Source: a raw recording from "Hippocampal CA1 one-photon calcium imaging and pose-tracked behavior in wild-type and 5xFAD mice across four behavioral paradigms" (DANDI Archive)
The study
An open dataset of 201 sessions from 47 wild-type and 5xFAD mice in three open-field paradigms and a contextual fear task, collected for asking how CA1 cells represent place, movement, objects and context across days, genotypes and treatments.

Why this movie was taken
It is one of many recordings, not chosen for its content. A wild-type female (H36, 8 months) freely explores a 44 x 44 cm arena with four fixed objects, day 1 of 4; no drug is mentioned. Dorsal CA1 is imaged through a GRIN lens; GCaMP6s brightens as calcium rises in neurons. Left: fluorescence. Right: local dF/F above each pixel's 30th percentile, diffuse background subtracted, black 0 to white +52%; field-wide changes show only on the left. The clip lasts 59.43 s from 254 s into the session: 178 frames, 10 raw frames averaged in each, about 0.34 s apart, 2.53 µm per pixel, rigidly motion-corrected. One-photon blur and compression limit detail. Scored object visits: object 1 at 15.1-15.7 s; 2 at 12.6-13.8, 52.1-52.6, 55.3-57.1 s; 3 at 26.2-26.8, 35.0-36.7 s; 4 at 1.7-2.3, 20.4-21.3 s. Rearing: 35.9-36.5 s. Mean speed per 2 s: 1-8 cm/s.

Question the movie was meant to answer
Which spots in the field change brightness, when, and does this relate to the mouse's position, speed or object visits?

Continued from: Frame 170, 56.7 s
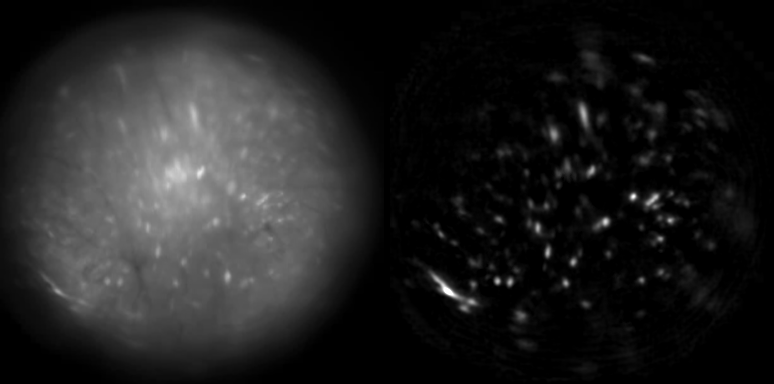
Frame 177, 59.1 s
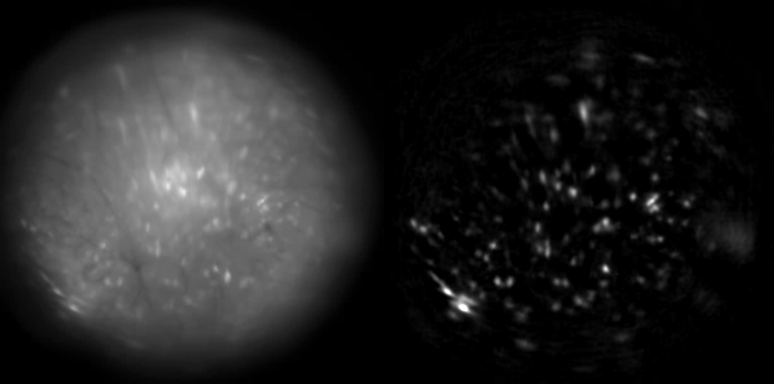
CA1 changes over to another set of cells just after the mouse leaves object 2 (57.1 s), having held a nearly stable pattern until 57.4 s. At the lower-left edge, a compact cell beneath the long streak starts to brighten by 57.8 s and saturates by 58.4 s, while the streak itself thins and weakens. These opposite courses suggest separate sources, so the streak and this cell are unlikely to be one uniformly active structure.

By 58.4 s, a cell low in the field, right of centre, and small cells in the left group also brighten. Another within the central cluster builds to 59.1 s, also in raw fluorescence. The compact cell right of the cluster and the elongated spots above it dim, fitting calcium clearance, while the lower-left pair persists.

Departure, new position or speed could drive this, but one exit cannot separate them. The many faint gains, crisper vessels and growing haze at the right edge suggest that a focus shift contributes.

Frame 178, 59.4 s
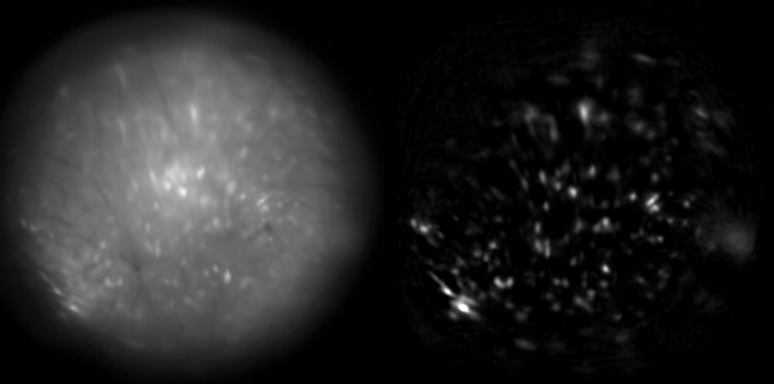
CA1 keeps almost the same cells active over this last third of a second, as expected when GCaMP6s decay is longer than the interval. The lower-left edge cell stays saturated beneath its streak, and the cells in and right of the central cluster change little, so no new strong recruitment is visible.

The lower-left pair becomes slightly brighter and its left member spreads toward the right one, so a close neighbour may be joining. Below the cluster, the left of two elongated spots also strengthens, and a faint spot appears to their upper right. However, arched haze strengthens above the cluster at the same time, so a focus shift could explain these small gains.

Across the clip, different small sets of cells took turns, with one large shared rise at 3.4-5.4 s. Many cells began firing before or after scored visits, so contact alone does not explain the turnover. A few cells below the cluster did return on all three object 2 visits, which suggests a response to that object or place; telling the two apart would need the mouse's track and a moved object.

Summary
CA1 neurons fire in sparse, changing sets. Spiking admits calcium, which brightens GCaMP6s within tenths of a second; here a typical cell then loses half its signal in about 3 s.

At 0 s a central cluster was strongly active and then cleared. From 3.4 to 5.4 s cells across the field joined in the clip's largest shared rise, tripling the number of bright spots. Looser waves followed near 8-10, 31-32 and 37-39 s, with a quiet spell around 18-24 s.

A lower-left cell peaked near 28.5 s and a neighbour near 32 s. The pair looked saturated in dF/F until about 37 s, but raw fluorescence was already declining. Cells just below then took over. Two other strong cells dominated at 46-49 s, new cells joined around the object 2 visits (52-57 s), and one at the lower-left edge saturated by 58.4 s.

Some cells fired more than once: two at the left after 5 s, another after more than 30 s.

Entorhinal and CA3 input, shaped by inhibition, probably drives this turnover, but no input was recorded.

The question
Partly answered. The movie shows well which spots change and when.

Object visits: many strong cells rose before scored contact (24.8-25.5 s, 53.4-55.1 s) or away from objects (46 s), so contact alone does not explain the activity. Object 2, visited three times, is the exception worth following: several cells below the cluster rose about half a second after each contact began (13.1, 52.7, 55.7 s). The rise patterns of visits some 40 s apart matched better than nearly all random pairs of moments. Object 3's two visits shared no such set, and object 4's only weakly. Object and place cannot be separated, and three visits are few.

Speed and position: overall brightness was somewhat lower when the mouse moved faster, but this did not recur in the same mouse on day 2 or in two other mice. Recruitment did not differ clearly between the centre zone and elsewhere. Single-cell place tuning needs the track. Focus shifts blur weaker changes.

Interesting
1. One cell low in the field, right of centre, is among the brightest in raw fluorescence throughout, yet varies by only about 6% and barely appears in dF/F. It is just as bright and steady in a day 2 clip. High indicator content is the simplest reading; steady firing remains possible. Several dimmer spots behave likewise. Structural co-labelling and two-photon imaging could test this.

2. The lower-left pair looked bright for about 10 s through object 3 contact, rearing and departure. Display saturation hides that both members were fading, taking about 6 s to lose half their signal, with a small rebound near 36 s. Slow calcium clearance or tapering firing fits better than continuous discharge. Electrophysiology could separate these.

3. The shared rise at 3.4-5.4 s followed the mouse's move from the centre to the wall, at 3-4 cm/s. Onsets spread over about two seconds, far longer than one sharp-wave ripple of about 100 ms (PMC3704508). In other work CA1 cells also synchronise outside ripples, during movement as well as rest (PMC12517686). A response to place or transition is therefore at least as likely; I am confident of the wave, not its cause. LFP recording and repeated crossings would help.

